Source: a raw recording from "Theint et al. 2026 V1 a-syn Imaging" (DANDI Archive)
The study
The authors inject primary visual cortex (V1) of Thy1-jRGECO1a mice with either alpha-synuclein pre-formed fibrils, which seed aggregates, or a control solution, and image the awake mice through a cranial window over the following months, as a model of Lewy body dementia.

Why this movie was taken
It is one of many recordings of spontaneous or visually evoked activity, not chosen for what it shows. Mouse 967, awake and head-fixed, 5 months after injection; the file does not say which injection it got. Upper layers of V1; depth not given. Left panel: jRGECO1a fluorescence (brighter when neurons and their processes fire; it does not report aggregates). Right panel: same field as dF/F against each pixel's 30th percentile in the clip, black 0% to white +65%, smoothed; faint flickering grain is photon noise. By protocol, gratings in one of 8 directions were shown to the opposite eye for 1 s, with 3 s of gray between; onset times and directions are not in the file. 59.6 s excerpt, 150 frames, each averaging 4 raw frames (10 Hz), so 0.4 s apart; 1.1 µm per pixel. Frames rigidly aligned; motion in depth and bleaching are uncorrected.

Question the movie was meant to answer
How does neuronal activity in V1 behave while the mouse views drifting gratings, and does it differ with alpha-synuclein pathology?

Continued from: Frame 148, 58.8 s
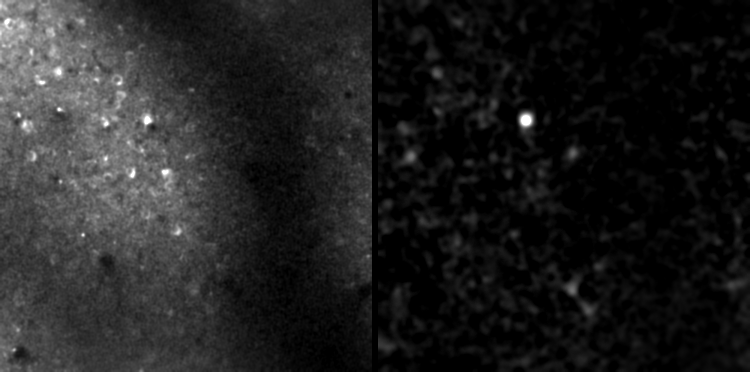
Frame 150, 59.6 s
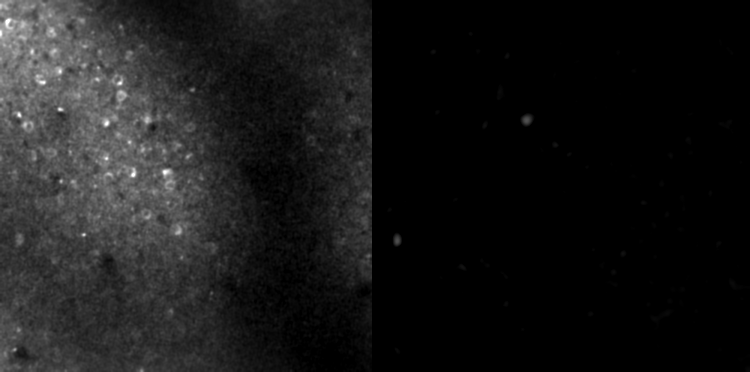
The network ends the clip in a lull about as deep as any so far, and the neuron that outlasted the earlier decline now goes quiet too. The bright-tissue soma beside the small dark vessel loses a third or more of its signal by 59.2 s and is only weakly raised by 59.6 s. This stepwise fall fits spiking that first slows and then stops, with calcium being pumped out and leaving jRGECO1a.

By 59.6 s neuropil and most somata lie about 9% below baseline, while many rings are sharp. Ebbing synaptic drive is therefore likelier than lost focus, and stable bright puncta that do not dim argue against weaker illumination or blood absorption. The lower-left soma stands out against this fall, probably through its own firing.

The branched streak I noted at 58.8 s is gone by 59.2 s; calcium in a dendrite could clear that fast, so its nature stays open. With injection and stimulus timing unknown, this clip cannot link individual bursts to gratings or any pattern to alpha-synuclein.

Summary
Upper-layer V1 neurons admit calcium when they spike; jRGECO1a reports it and fades as calcium clears. Over the minute, a sparse, changing minority of somata rose above a neuropil signal that swelled and sank. Neuropil pools many dendrites and axons, so it probably tracks shared synaptic and arousal drive. It stood 9 to 21% above baseline near 1.6, 14.0, 18.4, 32.8, 52.8 and 57.6 s, and 7 to 10% below it near 3.2, 5.6, 21.6, 32.0, 51.2, 56.0 and 59.6 s.

Individual cells did not simply follow it. The filled upper-left soma fired in repeated bursts, for example at 0, 12.8, 14.0, 33.2, 44.8, 52.8 and 57.6 s, and was quiet at the end. The soma beside the small dark vessel stayed bright at 58.8 s during a collapse, then faded.

Several shared signals fell by about half or more within 0.4 s. That is within the published clearance of Thy1-jRGECO1a in V1, a half-decay of roughly 110 to 180 ms (PMC6181368), so motion is not needed to explain it. Small, stable bright puncta kept their brightness while the neuropil rose and fell, which argues against illumination or blood absorption as the main cause. Slight movement in depth may contribute around 14 to 15 s and 57 to 59 s.

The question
The movie answers the first half partly. It shows sparse, heterogeneous activity on a fluctuating shared signal: different somata stand out at 0, 14.0, 32.8 and 52.8 s, and almost none at 59.6 s. Some cells recur, such as the filled soma and one lower-left soma seen at 21.2, 35.6, 51.6, 56.8 and 59.6 s. That fits intermixed tuned neurons, but spontaneous firing fits single cells equally well. A modest 4 s rhythm in the shared signal, the period of the gratings, suggests that part of it is visual. Without grating times and directions, tuning and single-cell responses cannot be assessed.

It does not answer the second half. The injection is unknown, no known control is available, and jRGECO1a does not report aggregates. Nothing here can be called normal or pathological.

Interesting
First, the shared signal carries a weak 4 s rhythm. A 4.0 s cycle with one harmonic explains about 19% of its variance, with similar phase in both halves of the clip. It explains 28 to 67% in three other grating recordings, including this mouse at 1 month, and about 1% in this mouse before a black screen at 6 months. The visual drive may be weaker here, or masked by arousal and movement. Confidence is low to moderate: a 4.8 s cycle fits almost as well, and the rhythm is faint in the first half. Aligning the trace to the stimulus log, running and pupil size would test this.

Second, the ringed upper-left neuron and its filled neighbour sometimes seem to take turns (43.2 to 44.8 s, 49.6 to 52.8 s). Over the whole clip, however, their signals are uncorrelated, and they are raised together about as often as chance predicts (for example 14.8, 46.8 and 57.6 s). Independent firing, perhaps with different tuning, is enough; mutual inhibition is not needed. Confidence is moderate. Direction-sorted trials would test the tuning.

Third, the filled soma looks filled only while it is active. At rest it shrinks to a small bright spot with little visible cell body. The spot may be indicator trapped in lysosomes, known for jRGECO1a, whereas nuclear filling was not seen in the published Thy1 lines (PMC6181368). The cell is therefore probably cut off-centre and unusually active rather than filled in its nucleus. Confidence is low. A depth stack, repeat imaging over weeks, and post-mortem staining for phosphorylated alpha-synuclein and cell type would help.

